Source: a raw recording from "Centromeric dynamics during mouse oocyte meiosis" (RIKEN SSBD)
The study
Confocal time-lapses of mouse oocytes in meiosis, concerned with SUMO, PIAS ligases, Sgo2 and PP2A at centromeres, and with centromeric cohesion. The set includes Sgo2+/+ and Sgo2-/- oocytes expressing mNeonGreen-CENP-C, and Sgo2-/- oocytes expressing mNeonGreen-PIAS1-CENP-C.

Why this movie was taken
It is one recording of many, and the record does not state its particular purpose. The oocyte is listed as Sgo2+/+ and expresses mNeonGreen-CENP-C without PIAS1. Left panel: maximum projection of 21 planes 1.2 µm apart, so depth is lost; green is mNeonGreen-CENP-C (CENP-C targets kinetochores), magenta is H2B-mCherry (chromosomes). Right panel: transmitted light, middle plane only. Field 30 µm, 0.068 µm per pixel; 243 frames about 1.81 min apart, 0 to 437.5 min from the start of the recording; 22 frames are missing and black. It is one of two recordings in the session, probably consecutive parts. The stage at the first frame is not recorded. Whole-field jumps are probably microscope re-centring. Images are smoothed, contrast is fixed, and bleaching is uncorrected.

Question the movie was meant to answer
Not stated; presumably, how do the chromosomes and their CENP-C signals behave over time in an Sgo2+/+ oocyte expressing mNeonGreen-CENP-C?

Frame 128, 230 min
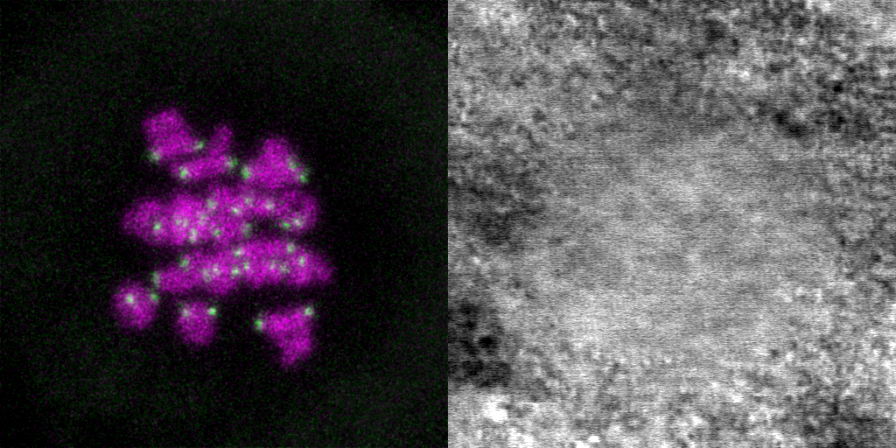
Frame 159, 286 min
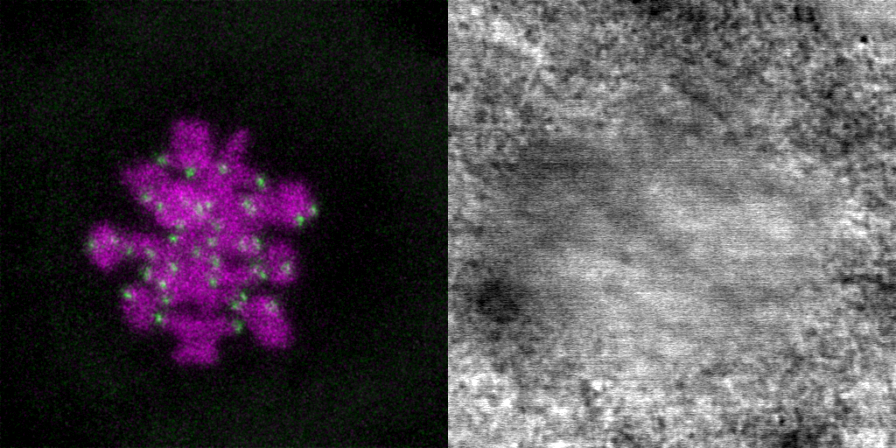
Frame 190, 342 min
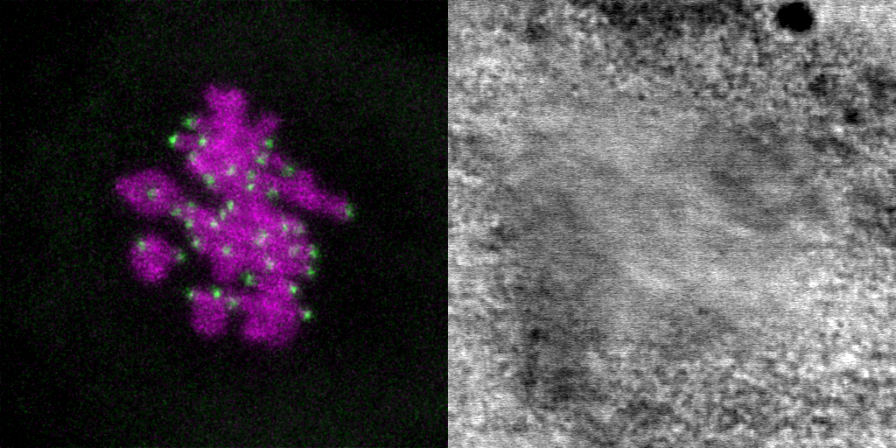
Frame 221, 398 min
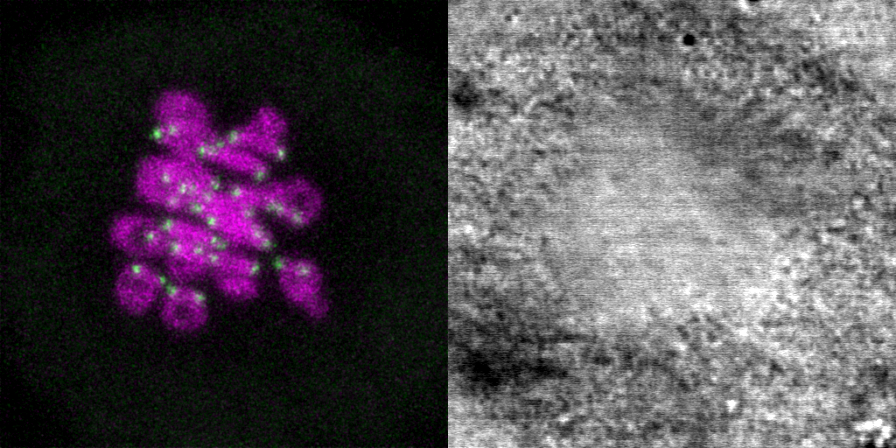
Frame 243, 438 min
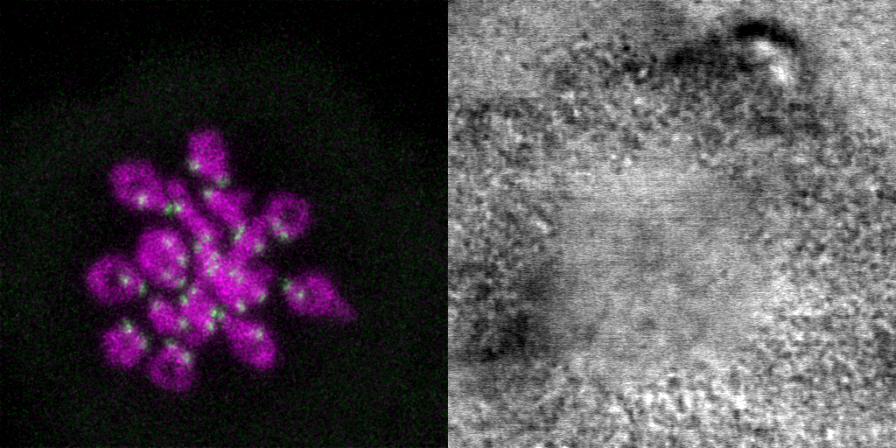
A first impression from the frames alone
Bivalent shapes may show crossover number and position: late rings, an early V and a ring with a tail. Seen: several rim bodies have pale centres by 398-438 min, each with two CENP-C foci near the inner side. One right-hand body has a pale centre plus an outward tail. Early on, a V carried both foci at its base. Established: mouse chromosomes are telocentric, so the notes' phrase 'chiasmata on both arms' cannot be literal. Successive loops of a bivalent tend to lie at right angles. Inference: in a view along the spindle, a loop between two chiasmata would lie in the plate plane and appear as a ring. A single chiasma near the centromere would leave distal arms splayed as a V. A second chiasma short of the chromosome end would give a ring with a tail. The movie may therefore allow crossover configuration to be compared with stretching and position in one live oocyte.

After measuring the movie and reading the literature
Paired chromosomes look like rings late in meiosis
Late in one mouse egg cell's first meiotic division, three or four of the four to eight paired chromosomes that stand clear at the plate's edge look like small closed rings, which might be loops between two crossover sites, although that cause was not tested.

In meiosis I each mouse chromosome pair is held together by one or a few chiasmata. Mouse centromeres lie at one chromosome end, so the pair's shape depends on where the chiasmata fall. The first reader proposed that rings, a V and a tailed ring in this movie show that arrangement. Chiasmata were not measured: that needs the original 21 planes, a spread of the same oocyte and a second oocyte seen end-on, none available here.

What is seen is narrower. In one oocyte, after about 370 min, roughly 3-4 of the 4-8 isolated rim bodies per listed frame are closed rings. Every one of the 23 readable frames 219-243 has 2-5, none was scored at frames 1-60, and simulated solid discs with similar noise do not explain them. A maximum projection tends to fill holes, but could lay parts at different depths into a ring. At most 8 of 20 bivalents could be scored in these frames.

The late view is probably a tilted end-on one: projected distance between the two CENP-C foci falls from 2.7 to 1.4 µm. Their vectors are parallel, but were so early as well. A loop between centromeres and a first chiasma would be near edge-on in such a view, so an open ring is more naturally a loop between two chiasmata; that is inference. One or two crossovers per chromosome is usual in mouse oocytes.

Several measurements go against a simple reading. Hollowness follows the projected separation in the left body (0.51) but not in the lower-left (0.01), and inversely in the right one (-0.58). The left body had closely spaced foci early without a hole. Some 84% of late isolated regions are partly hollow, so general arm resolution may be at work. Two outward arms touching at their ends would look the same.

The V is clear early, with both foci at its base; one proximal chiasma is plausible and untested, and its late identity was not followed. The tailed body has a clear tail, but its pale centre did not pass the ring threshold in the frames listed.

None of the 5 other movies clearly repeats the rings, and none offers an equivalent late end-on view. PIAS1 L6 in a round view had none in 100 sampled regions. Neither generality nor any link to genotype is established.

The source paper was not retrievable. The nearest paper opened, PMC4507009, uses the same live assay without bivalent-shape scoring in the passages read. What remains is a sound sighting of late ring-shaped bivalents in one oocyte, with a textbook explanation that is plausible, somewhat below even odds, and not demonstrated.

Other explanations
1. Single-chiasma bivalents whose two distal arms curve outward and touch, making a false ring (about 25%). For: V and ring would differ only in whether arm ends meet. Against: 2-5 closed rings in all 23 readable frames of the last 45 min. 
2. General late resolution of arms or sister chromatids, or a hollow compact bivalent, whatever the crossover number (about 20%). For: hollowness is late and nearly general (84% of late isolated regions). Against: closed rings and more solid bodies coexist in a frame. 
3. Projection or neighbouring gaps (about 5-10%). A maximum projection of solid bodies does not open a hole, and tends to fill one; but parts at different depths could be laid over each other to look like a closed ring, and V or tail can be foreshortened. Against simple gaps: isolated bodies with dark background around them, each with its own foci. 
4. Noise, saturation, bleaching, smoothing or display (under 5%). Against: solid-disc null and negligible late saturation. Slight early saturation (0.1-0.3% of pixels) could lower contrast a little. 
5. Viewing angle alone (about 10%). For: the left body's hole appears as separation shortens. Against: no closed rings at frames 1-60 despite short separations, although these may be unstretched rather than polar, so not decisive.

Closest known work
Nearest opened: PMC4507009 (passages): live mouse oocytes with CENP-C and H2B-mCherry, tracking stretch between homologous kinetochores. Same assay; no ring, V or chiasma scoring in the passages read. What is left as new is only the sighting of late ring-shaped rim bivalents in one live oocyte. 
PMC9283534 (passages): one or two MLH1 foci on most mouse oocyte chromosome arms in fixed pachytene spreads; no metaphase shape, not live. 
PMC8949218 (passages): review describing late bivalents as cross-shaped in worms and mice, rings or rods in plants; no live rings in mouse oocytes in the passages read. 
PMC4755749 (passages): human oocyte bivalent and kinetochore geometry, not crossover number. 
PMC12734326 (not opened; abstract): scores one or two chiasmata in insect diakinesis bivalents. 
Reading chiasma number from bivalent shape, and successive loops at right angles, are textbook cytology (established knowledge).

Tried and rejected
Pooled hollowness against projected focus separation over the whole movie gave no relation (rho -0.03); by period rho was 0.13, 0.18, 0.04 and 0.28. Single-body late tracks disagree: left 0.51, bottom 0.36, lower left 0.01, right -0.58. Automatic tracking of the triangular body from frame 61 ended on the bottom ring's coordinates by about frame 144, although a check shows different bodies, so it was rejected and the bottom track is suspect. The tailed body gave only 3 tracked regions. Whether rings stretch less cannot be tested: projected separations mix angle and stretch, and ring-track bodies themselves reach 3.1-3.5 µm. The V's late identity was not tracked. The first segmentation run returned no output and was rerun.

